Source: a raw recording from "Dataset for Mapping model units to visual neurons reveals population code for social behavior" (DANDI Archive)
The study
The authors ask how the types of lobula columnar (LC) neuron, which carry visual signals from the optic lobe to the central brain, together encode the sight of a female and guide male courtship in Drosophila. They silence LC types in courting males, fit a neural network model to the behaviour, and image calcium in five types (LC6, LC11, LC12, LC15, LC17).

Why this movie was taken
It is one of many recordings collected to measure LC responses to visual stimuli. A head-fixed male (4-7 days old) on an air-supported ball faced a screen on its right showing moving spots and an animated female. The right-hemisphere optic glomerulus, the massed axon terminals of one LC type (not named in the file), was imaged in a single two-photon plane with GCaMP6f, which brightens with calcium. Left: fluorescence. Right: smoothed rise above each pixel's 25th percentile in this clip. The clip spans 59.7 s of a longer session (200 frames, about 0.3 s apart, each averaging 15 raw frames); sideways motion was corrected, depth motion and bleaching were not. Stimulus times and scale are not recorded. The clip was not chosen for its content and may be uneventful.

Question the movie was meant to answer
Does calcium in the terminals of this LC type change during the session, and if so when, where and by how much?

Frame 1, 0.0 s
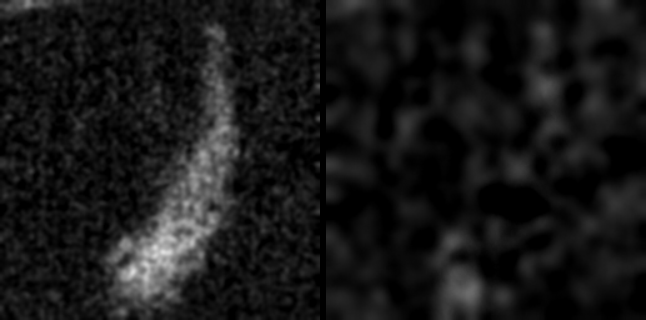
The curved, tapering band is an optic glomerulus, where the axons of one LC type, usually some tens to over a hundred cells per hemisphere, bundle and synapse onto central-brain neurons. Each LC neuron spreads its dendrites over a small patch of the lobula and pools local visual signals there. When a preferred feature, such as a small moving object, crosses that patch, the cell depolarises, voltage-gated calcium channels open in its terminals, and the calcium that drives transmitter release also binds GCaMP6f. Other work shows that most glomeruli largely discard the retinal map, so activity here should report what was seen more than where. The experiment asks when the male's terminals respond to spots and an animated female.

At this moment the terminals look close to rest. GCaMP6f outlines the whole glomerulus, brightest at its broad end and fading toward the thin tip, which probably reflects how many labelled terminals lie in the plane as well as their resting calcium. The rise above baseline is faint and patchy, and similar patches lie outside the glomerulus, so most of it is photon noise. A slightly stronger patch at the broad end could be weak terminal activity, but one frame cannot establish that.

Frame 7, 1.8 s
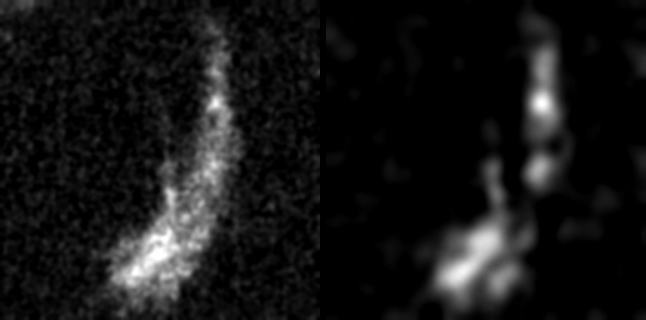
Part of the LC population has probably just fired: calcium rises sharply in some terminals, within about one 0.3 s frame, a speed that fits a burst of calcium entry reported by GCaMP6f. The patch at the broad end, which I called doubtful, persists through the preceding second and strengthens slightly by 1.5 s, so it was probably more than photon noise. At 1.8 s the broad end is about a quarter brighter than in the first second, the thin arm nearly half brighter with one strong bead, and the core of the middle barely rises. A fine process beside the glomerulus, faintly visible before, brightens where it meets the glomerulus and looks like a single axon or branch.

This patchiness suggests that a subset of axons is active, as expected if a small object crosses only some cells' receptive fields, though the stimulus is unknown. The whole field, labelled or not, has also been darkening since about 1.2 s, which explains part of the fading of tissue at the field's edge. The arm's tip and the outer broad end do not dim, so a depth shift is probably small. Whether the signal decays like a transient will help confirm this.

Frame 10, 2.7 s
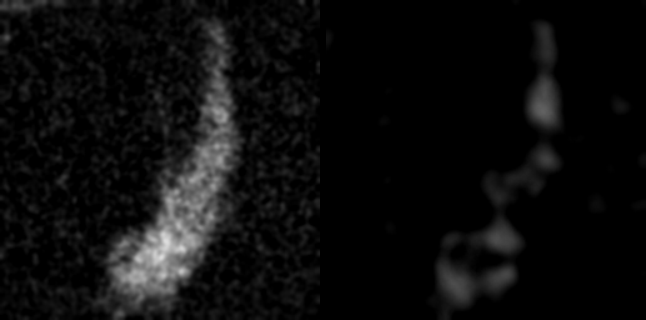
The activity is subsiding: calcium stays near its peak for three frames, 1.8 to 2.4 s, then most of the rise is lost by 2.7 s, leaving a patchy residue. Terminals pump and buffer calcium after their channels close, and GCaMP6f releases it over a few hundred milliseconds, so this abrupt rise, short plateau and quick fall fit one brief burst. At its height, at 2.1 s, the glomerulus as a whole is about 35% above its low baseline and the arm about 70%.

The burst was not uniform. The arm and broad end are already high at 1.8 s, a bead where the fine process meets the glomerulus peaks at 2.1 s, and the middle goes on rising until 2.1 to 2.4 s. Some axons may have been recruited a few tenths of a second later, perhaps as a stimulus moved across their receptive fields, but this is a guess.

The whole field darkens evenly at the same time, most at 2.4 s, and is still dark at 2.7 s, which hides part of the late signal and makes the fall look earlier than it was. The light lost is probably stray light from the screen rather than anything from the terminals; if so, the screen changed as these axons fired. The glomerulus keeps its tip and outer margin, so a depth shift is a poor explanation for the burst.

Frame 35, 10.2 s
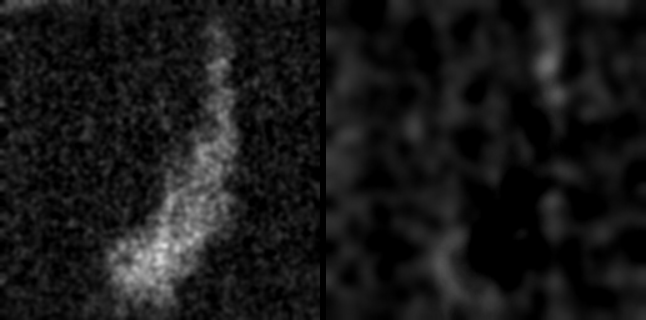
A subset of this LC type's axons has probably fired a second time, near 7.5 s, in almost the same pattern as the burst near 2 s. Calcium is close to rest from 3.0 to 6.9 s, then rises from 7.2 s in the broad end, the middle and the arm together and peaks at 7.5 s with the glomerulus about 25% above its low baseline, roughly two thirds of the first burst. The beads repeat as well, including the one where the fine process meets the glomerulus, so the same boutons or branches were probably active again. The rise fades through 7.8 s and is nearly gone by 8.1 s, which fits calcium clearance and GCaMP6f unbinding.

The event looks weaker and shorter than it was because the whole field darkens evenly from 7.2 to 8.7 s, even more than near 2 s. Both bursts began as such a darkening set in. It is probably a loss of stray screen light, which would place both rises at changes on the screen, but the stimulus itself is not recorded. The arm's tip, outer broad end and tissue at the field's edge hold steady once the darkening is allowed for, so movement in depth does not explain it.

From 9.0 to 10.2 s the terminals are near rest again, with low rises recurring only at the outer margin of the broad end and in the arm. Slightly raised calcium in a few axons could do this, but so could a small tilt.

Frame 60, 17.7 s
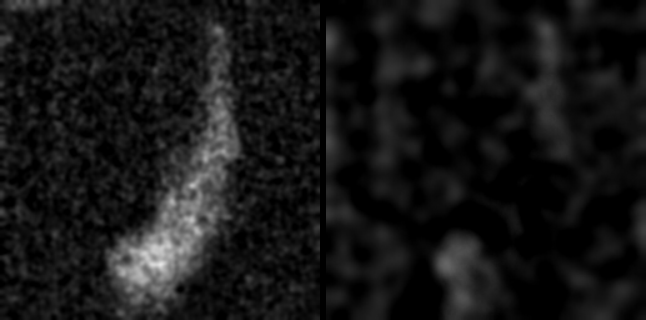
The terminals remain quiet. In no frame from 10.2 to 17.7 s does the glomerulus as a whole rise more than about 4% above its low baseline, against about 35% and 25% in the two bursts, so this LC type was not driven strongly in this stretch. The one local exception is a bead in the arm that brightens at 13.2 s for about a frame, too brief and weak to establish firing.

A weak rise keeps returning at the broad end and in the thin arm, changing shape without building or decaying like a transient. Tonic calcium in a few axons could cause this, but much of the core sits near or below its 25th percentile, so those pixels must be brighter for most of the clip. A slightly different depth or tilt would explain raised margins beside a low core; higher calcium in the core later on is the alternative. The broad-end patch before the first burst, which I read as probably more than noise, may therefore be this same standing pattern rather than early firing.

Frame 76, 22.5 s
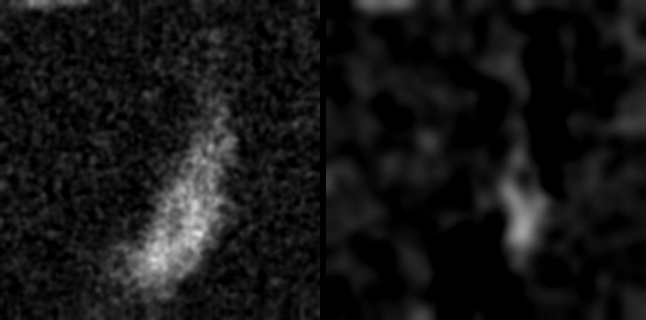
The glomerulus has probably shifted in depth, perhaps as the walking male's brain moved, so that different terminals now lie in the imaging plane. Between 17.7 and 18.6 s the core rises above baseline while the thin arm and the outer margin of the broad end dim, reversing the earlier pattern of raised margins beside a low core. Calcium entry would brighten the active axons, but would not by itself erase the arm's resting outline. The arm partly returns by 20.1 s as the core weakens, then fades again by 22.5 s as the core brightens, and tissue at the field's edge also changes.

This see-saw strengthens the depth or tilt reading of the earlier standing rises. Some firing in core axons may be superimposed, but the core rises and falls irregularly without a clear decay, and the fine process beside the glomerulus does not clearly reappear. I would not count these rises as visual responses.

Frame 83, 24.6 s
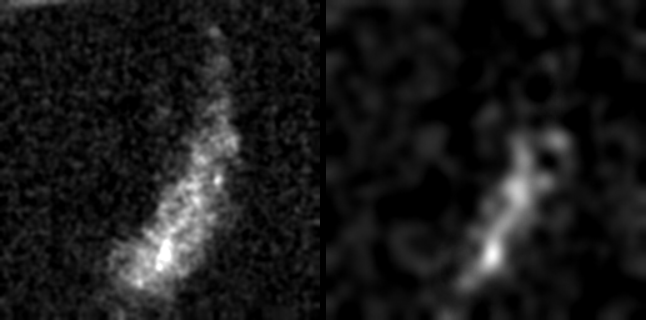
A subset of axons has probably begun to fire again. The core's rise from the last note subsides by 23.1 to 23.4 s, then calcium climbs again from 24.0 s and, at 24.6 s, becomes concentrated in a narrow streak along the glomerulus, strongest at a compact spot in the broad end. Smaller beads on the middle's margin brighten with it. In the fluorescence the spot is distinctly brighter than its neighbours, as expected if calcium entered a few boutons or axon branches rather than the whole population.

Unlike the earlier see-saw, this rise occurs while the thin arm stays visible, which favours activity over a depth shift alone. However, the texture of the glomerulus becomes coarser and tissue at the field's edge changes again, so bright terminals may also have moved into the plane. The fine process that accompanied the first burst does not clearly return, so different axons may be involved. A smooth decay of the spot would support firing.

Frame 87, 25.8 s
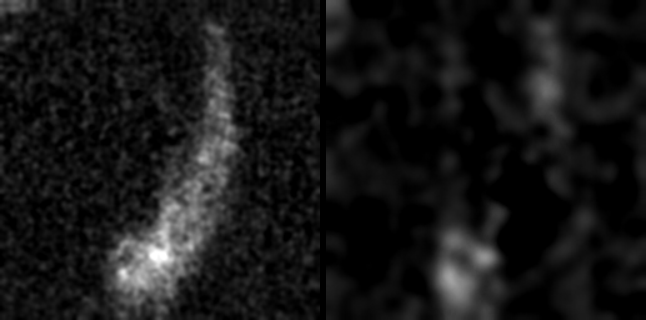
The streak has ended, and firing in a few axons is the better, though not certain, explanation for it. The streak and its marginal beads hold through 24.9 s, then drop sharply by 25.2 s. That is no faster than the end of the burst near 2 s, when most of the rise was also lost within one frame, so the speed alone does not argue against calcium. The core at 24.6 to 24.9 s is also about a fifth brighter than in quiet moments when the arm, outer margin and field's edge look the same, so depth as judged from those parts would not produce it.

The plane is nevertheless moving, and the two cannot be fully separated. The glomerulus changes shape in the same step as the streak ends: its coarse texture smooths out and the thin arm fills in. By 25.8 s the arm and outer broad end are above baseline while the core is below it, the same see-saw seen earlier. A compact spot in the broad end brightens from 25.5 to 25.8 s, somewhat closer to the arm than the first, so it may be a different bouton. Calcium entry there is possible, but with the plane shifting I would not count it as a response.

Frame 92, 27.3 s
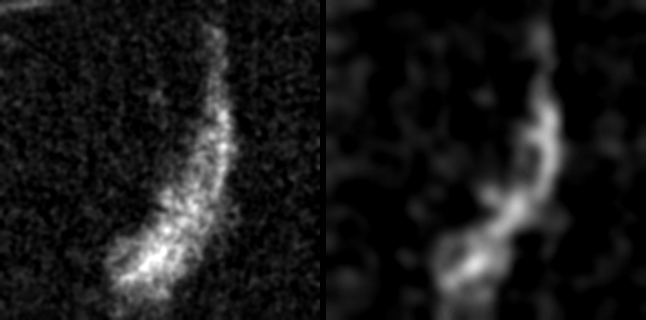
Calcium has probably risen in many of this LC type's axons at once, a strong response like those near 2 and 7.5 s. From 26.1 to 26.4 s the earlier pattern persists, with the arm and outer broad end slightly raised and the core low. A weak streak then forms in the lower middle at 26.7 to 27.0 s, and at 27.3 s, within one frame, the rise becomes strong and nearly continuous from the broad end through the middle into the base of the arm. The core is about a third brighter than in quiet moments at a similar depth. Core and arm now brighten together, whereas the see-saw traded one for the other, so calcium entry is the better explanation.

A depth shift probably adds little here: the arm's tip, the outer broad end and the tissue at the field's edge keep about the brightness they had at 27.0 s. The outer flank of the lower middle stays near or below baseline, so the active axons do not fill the whole glomerulus. The compact spot at 25.8 s was gone by 26.1 s, so it remains no evidence of firing.

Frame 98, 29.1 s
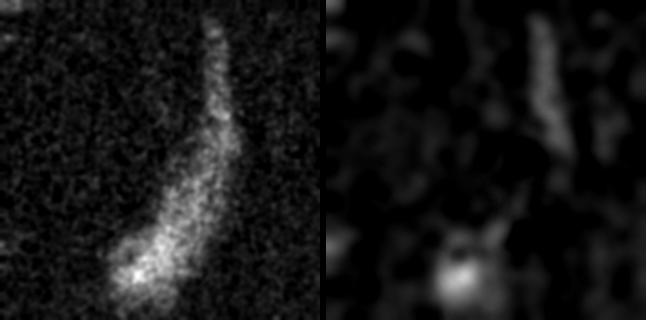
A few axons or branches of this LC type have probably fired in two brief bursts about a second apart. The rise at 27.3 s narrows by 27.6 s into a forked streak, collapses most of the way to baseline at 27.9 s, then returns along nearly the same fork at 28.2 s and strengthens by 28.5 s, when fine bright processes can be traced through the fluorescence. Such narrow, repeating paths suggest particular axons rather than the many I proposed at 27.3 s. At each peak the core is about a third brighter than in quiet moments at a similar depth. GCaMP6f is fast enough to follow bursts at this spacing, and repeated passes of a stimulus could drive them, but that is a guess.

A plane rocking back and forth could also redraw a fork, but the arm's tip and outer broad end do not dim and recover in step with it, which favours firing. By 29.1 s the arm is slightly raised over a low core, the earlier standing pattern. A compact spot in the broad end, faint at 28.8 s, is brightening as the fork fades; it lies farther from the arm than the spot at 28.5 s, so it may be another bouton.

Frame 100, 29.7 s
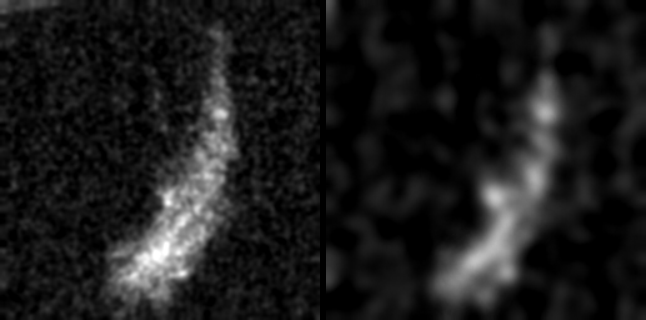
Calcium has probably risen again across a subset of axons, in the third such rise since 27.3 s. At 29.4 s only a weak streak crosses the lower middle. Within the next frame the rise runs almost continuously from the broad end to the base of the arm, with discrete beads on the inner margin of the middle, near the broad end and at the arm's base. These are probably boutons or short branches. The bead on the inner margin sits where the fine process meets the glomerulus and where calcium also peaked in the bursts near 2 and 7.5 s, so the same terminals may be active again.

The three rises, strongest near 27.3, 28.5 and now 29.7 s, are about 1.2 s apart. A repeating stimulus could drive that, and so could rhythmic brain movement. Movement is the weaker explanation: the arm's tip dims a little, but the outer broad end and the tissue at the field's edge hold their brightness while the core jumps. The compact spot seen at 29.1 s was gone by 29.4 s, too brief to establish firing.

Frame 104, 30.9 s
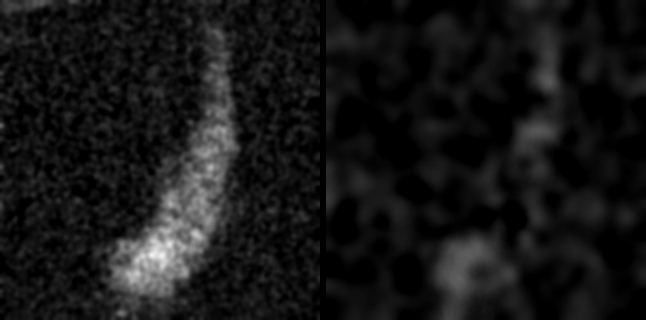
A subset of this LC type's axons has probably completed a calcium transient, with a clear rise and decay like those near 2 and 7.5 s. The rise at 29.7 s carries on into 30.0 s, when beads on the inner margin of the middle, near the arm's base and at the broad end's margin stand out in the fluorescence, as expected if calcium entered particular boutons. The pattern closely resembles the first two bursts, more than it does the forks at 27.3 and 28.5 s, so different groups of axons may have led the successive rises. Most of the glomerulus then falls steeply by 30.3 s, but the inner-margin bead stays in place, dimmer, through 30.6 s and is nearly gone by 30.9 s. That staged decline suits calcium clearance and GCaMP6f unbinding.

The arm's tip and the field's edge change little from peak to decline, so depth movement is probably a minor part of it. The glomerulus ends smoother, with the broad end and arm weakly raised over a low core, the earlier standing pattern. Because the beads peaked at 30.0 s, not 29.7 s, the regular 1.2 s rhythm I proposed is weaker.

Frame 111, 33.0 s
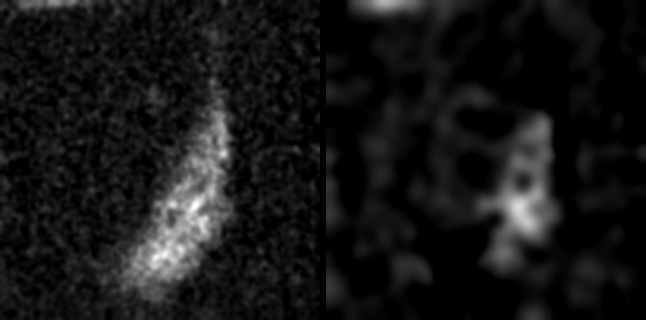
The glomerulus has probably shifted in depth again, bringing a different set of core terminals into the imaging plane. Until 31.8 s the terminals stay near rest, with the weak standing rise at the broad end and in the arm. By 32.4 s that rise has gone and the arm is thinning; the core then lifts weakly and, by 33.0 s, strongly in the lower middle, while the arm almost vanishes and the broad end's outer margin retracts. Tissue at the field's edge, outside this glomerulus, brightens alongside the core, which firing of these axons alone would not explain.

Calcium entry may still add to the compact peak in the lower middle, which intensifies within one frame, but a staged decay would be needed to support it. A faint trace resembling the fine process appears beside the arm at 31.2 and 31.8 s without a strong rise in the glomerulus, so its earlier reappearances are weaker evidence of firing than I suggested.

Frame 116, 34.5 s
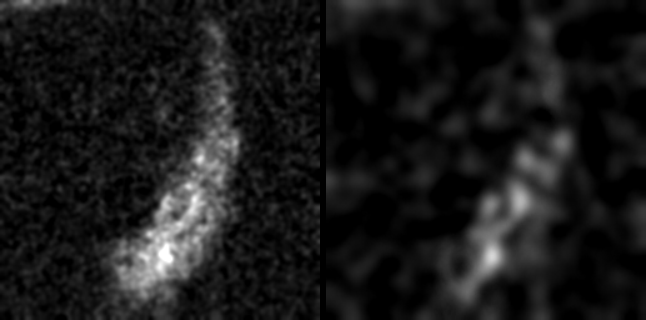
A few axons or boutons of this LC type have probably begun a new calcium rise, after a second of mostly shifting plane. The compact lower-middle peak at 33.0 s did not decay in stages: it drops by 33.3 s, returns at 33.6 s as a bar lying at a different angle with a patch in the broad end, then weakens by 34.2 s to a faint streak. Terminals redrawn in a new shape at each step suggest movement more than one decaying burst, although a brief second burst at 33.6 s is possible.

By 34.5 s the streak breaks into discrete beads, strongest at a spot in the broad end, and the fluorescence shows the same spot and a loop of bright processes above it. The thin arm fills back in at the same time, unlike at 33.0 s, so the see-saw explains this less well. The coarser texture, as at 24.6 s, means new terminals may also have entered the plane; the beads' decay should help decide.

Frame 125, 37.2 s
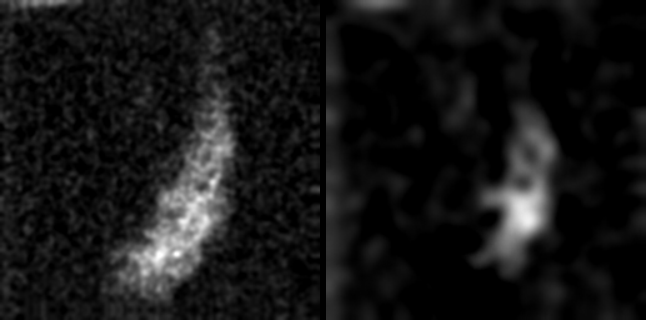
A subset of this LC type's axons may be firing again in the lower middle, but the glomerulus has probably also returned to the depth it reached at 33.0 s. The earlier broad-end spot holds its place through 34.8 s, while the beads nearer the arm fade and a two-lobed patch grows in the lower middle; the spot is gone by 35.4 s. That persistence suits a brief calcium rise in one or a few boutons, but the glomerulus smooths as it disappears, so the decay test remains inconclusive.

From 35.4 to 36.6 s the core carries only a weak rise that changes shape, while the arm and then the broad end's outer margin dim, as in the see-saw. By 37.2 s the lower middle climbs strongly. The arm does not dim further after 36.6 s, which leaves room for added calcium entry, but tissue at the field's edge brightens as well, as at 33.0 s, so I would not yet call this a response.

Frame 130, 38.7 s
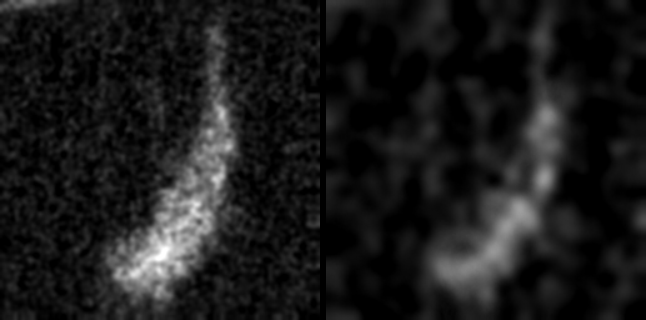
The lower-middle peak has given way to a rise that probably includes firing, although the glomerulus is also returning from a shifted depth. At 37.5 s the signal spreads within one frame from the lower middle toward the broad end and into the arm's base, while the tip and outer margin are still dim; a simple return of the plane would refill those margins too, so calcium entry probably adds to it. By 37.8 s the core has fallen partway, fast enough for calcium clearance, while tissue at the field's edge fades and recovers, so different terminals were probably moving into the plane as well.

At 38.1 s a bar of raised signal crosses the lower middle and runs up toward the arm, replaced at 38.4 s by two compact spots joined by a streak. Together with 38.7 s these follow much the same path as the forks at 27.3 to 28.5 s, and the core at 38.4 s is about a quarter brighter than in quiet moments at a similar depth. The same axons may therefore have fired again, more weakly and with a less steady shape. A peak followed by a bar also occurred from 33.0 to 33.6 s; a repeated stimulus or the brain retracing a movement could cause this. By 38.7 s the arm has refilled and a weaker streak runs into the outer broad end, suggesting a return toward the earlier depth.

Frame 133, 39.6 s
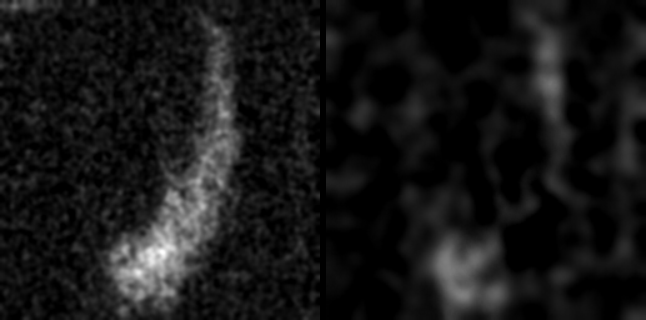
The terminals have probably gone back to the depth and near-resting state seen between earlier events, with no convincing new firing. The return I suggested at 38.7 s was not steady: at 39.0 s the arm dims and the raised streak narrows along the core, then by 39.3 s the arm and broad end rise while the core drops. By 39.6 s much of the lower middle is at or below baseline, although its axons still outline the glomerulus. That exchange between core and margins is the familiar see-saw, and tissue at the field's edge breaks up alongside it, so movement explains it better than calcium clearance alone.

The broad end stays raised for two frames, so slightly higher calcium in its boutons is possible, but its standing rise at this depth looks similar. A faint line meeting the middle's inner margin at 39.6 s may be the fine process; if so, its appearance without a strong rise again suggests that depth, not firing, can reveal it.

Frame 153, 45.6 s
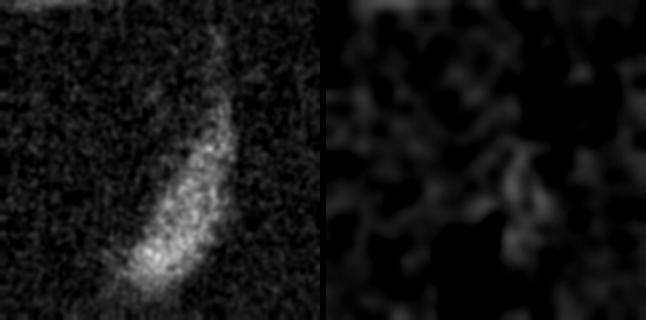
The terminals stay near rest until about 43.5 s, a few of them may then fire briefly, and the glomerulus probably shifts in depth again. From 39.6 to 42.6 s the arm and broad end keep their weak standing rise over a low core. At 40.5 s the fine process runs beside the arm while the glomerulus is quiet, which supports the view that depth alone can reveal it.

At 44.4 s a beaded streak appears from the middle into the broad end, holds through 44.7 s and is gone by 45.0 s; one spot is also bright in the fluorescence. The arm and outer broad end stay visible throughout, and a rise confined to narrow, beaded paths suits brief firing in a few axons or boutons. It is weak, adding only a few percent to the glomerulus as a whole, so it remains tentative.

At 45.6 s the arm almost vanishes, the broad end's outer margin retracts and the lower middle is slightly raised, while tissue at the field's edge brightens. This resembles 33.0 s without the strong core peak, so that depth does not by itself require a large rise; added firing at 33.0 s becomes somewhat more plausible.

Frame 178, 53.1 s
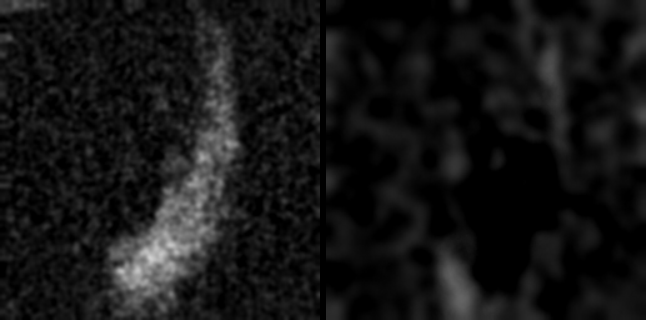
The glomerulus has probably stayed near the 45.6 s depth for about five seconds and then moved back, carrying one set of core terminals out of the imaging plane and another in. The core rise is weak and beaded at 46.8 s, strongest for a single frame at 47.4 s, when it reaches about 35% above its low baseline and touches the arm's base, and then persists at a lower, changing level to 50.7 s, when it is split into two patches. The arm stays thin and almost vanishes at 49.2 s. By 51.9 s the arm and outer broad end fill in while the core drops below baseline, and tissue at the field's edge dims; the core remains low at 53.1 s.

A core raised throughout 46.8 to 50.7 s outlasts a single brief GCaMP6f transient. Repeated firing could sustain it, and may explain the step at 47.4 s, but the reciprocal exchange with the arm favours movement. Because the arm is fainter at 49.2 s than at 45.6 s, a slightly further shift can bring a larger core rise, so I no longer take 45.6 s as support for firing at 33.0 s.

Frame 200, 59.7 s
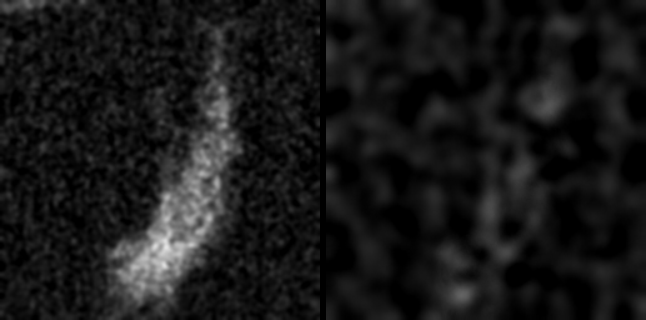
The LC terminals end the clip close to rest, with the see-saw fading rather than giving way to a new burst. At 54.3 s the core partly recovers while the arm and outer broad end lose their rise; by 55.2 s this has reversed, as a rocking plane would do. The low core then largely fills in by 57.6 s, leaving little above background. At 58.5 s the broad end and arm are weakly raised together, the core lifts by about 15% at 58.8 to 59.1 s, and at 59.7 s the rise has become faint streaks in the middle and spots in the arm and broad end. A few boutons could be slightly active, but these patterns do not persist.

Over the clip, the rises at 1.8 to 2.4 s, at 7.5 s and in three pulses from 27.3 to 30.0 s are the best candidates for brief, partial activation of this LC type. The first two came as the whole field darkened, probably through a change in stray screen light, so they may be tied to something on the screen. Without stimulus times, none can be assigned to a spot or the female.

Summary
Each LC neuron pools visual signals from a small patch of the lobula and sends an axon to this glomerulus. There, calcium entering its terminals drives transmitter release onto central-brain neurons and brightens GCaMP6f. The terminals spent most of the minute near rest. Brief, uneven rises that best fit firing in a subset of axons came at 1.8 to 2.4 s, near 7.5 s, and in three pulses peaking at 27.3, 28.5 and 30.0 s. The rises near 2, 7.5 and 30 s share one pattern, with the same bead on the inner margin; those at 27.3 and 28.5 s share a forked path. Weaker rises at 24.6, 34.5 and 37.5 to 38.7 s probably include firing, and one at 44.4 s may. The longer core rises at 18.3 to 23, 33.0, 36 to 37.2 and 45.6 to 51 s, when the core brightened as the arm faded, mostly reflect the brain shifting in depth.

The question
The movie answers this partly. Terminal calcium probably changed at least five times, each for about a second or less, along much of the glomerulus but unevenly. Compared with quiet moments when the arm's tip, outer margin and field's edge looked the same, the whole glomerulus rose by about 28% at 2.1 s, 21% at 7.5 s and 18 to 22% in the three pulses, and its lower middle by about 30 to 40%. These sizes are approximate, because depth was judged only from those few cues. The event at 7.5 s is easy to miss: the whole field darkened from 7.2 to 8.7 s, as it had near 2 s, and this hid much of the rise. Similar darkenings occur in other flies' recordings, sometimes with no rise, so darkening alone does not create one. It is probably a drop in stray screen light, but without stimulus times no rise can be tied to a spot or the female.

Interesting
First, the bead on the inner margin, where the fine process meets the glomerulus, was among the brightest places near 2, 7.5 and 30 s, and the forked path lit up twice within about a second. Particular axons may have fired repeatedly, different ones leading different rises. Confidence is moderate; sparse labelling with a calcium-independent red marker and fast volumetric imaging would test it.

Second, the bursts near 2 and 7.5 s began as the whole field darkened. If stray screen light fell because something dark appeared, these are the best candidates for visual responses; another laboratory imaging these glomeruli filtered its projector light to keep it out of the green channel [PMC9651947]. The link is a guess; the session's stimulus log or a photodiode would settle it.

Third, many rises cluster between 24 and 39 s, when the plane also shifted often. In other work, walking weakened responses to a small spot in LC11, LC12 and LC15 but not significantly in LC6 or LC17 [PMC9651947], so walking alone would not be expected to add such rises. Visual stimulation that both moved the male and drove the cells, or movement that mimics activity, could create the cluster. Confidence is low; ball tracking with motion-corrected volumes, with and without stimuli, would separate these.

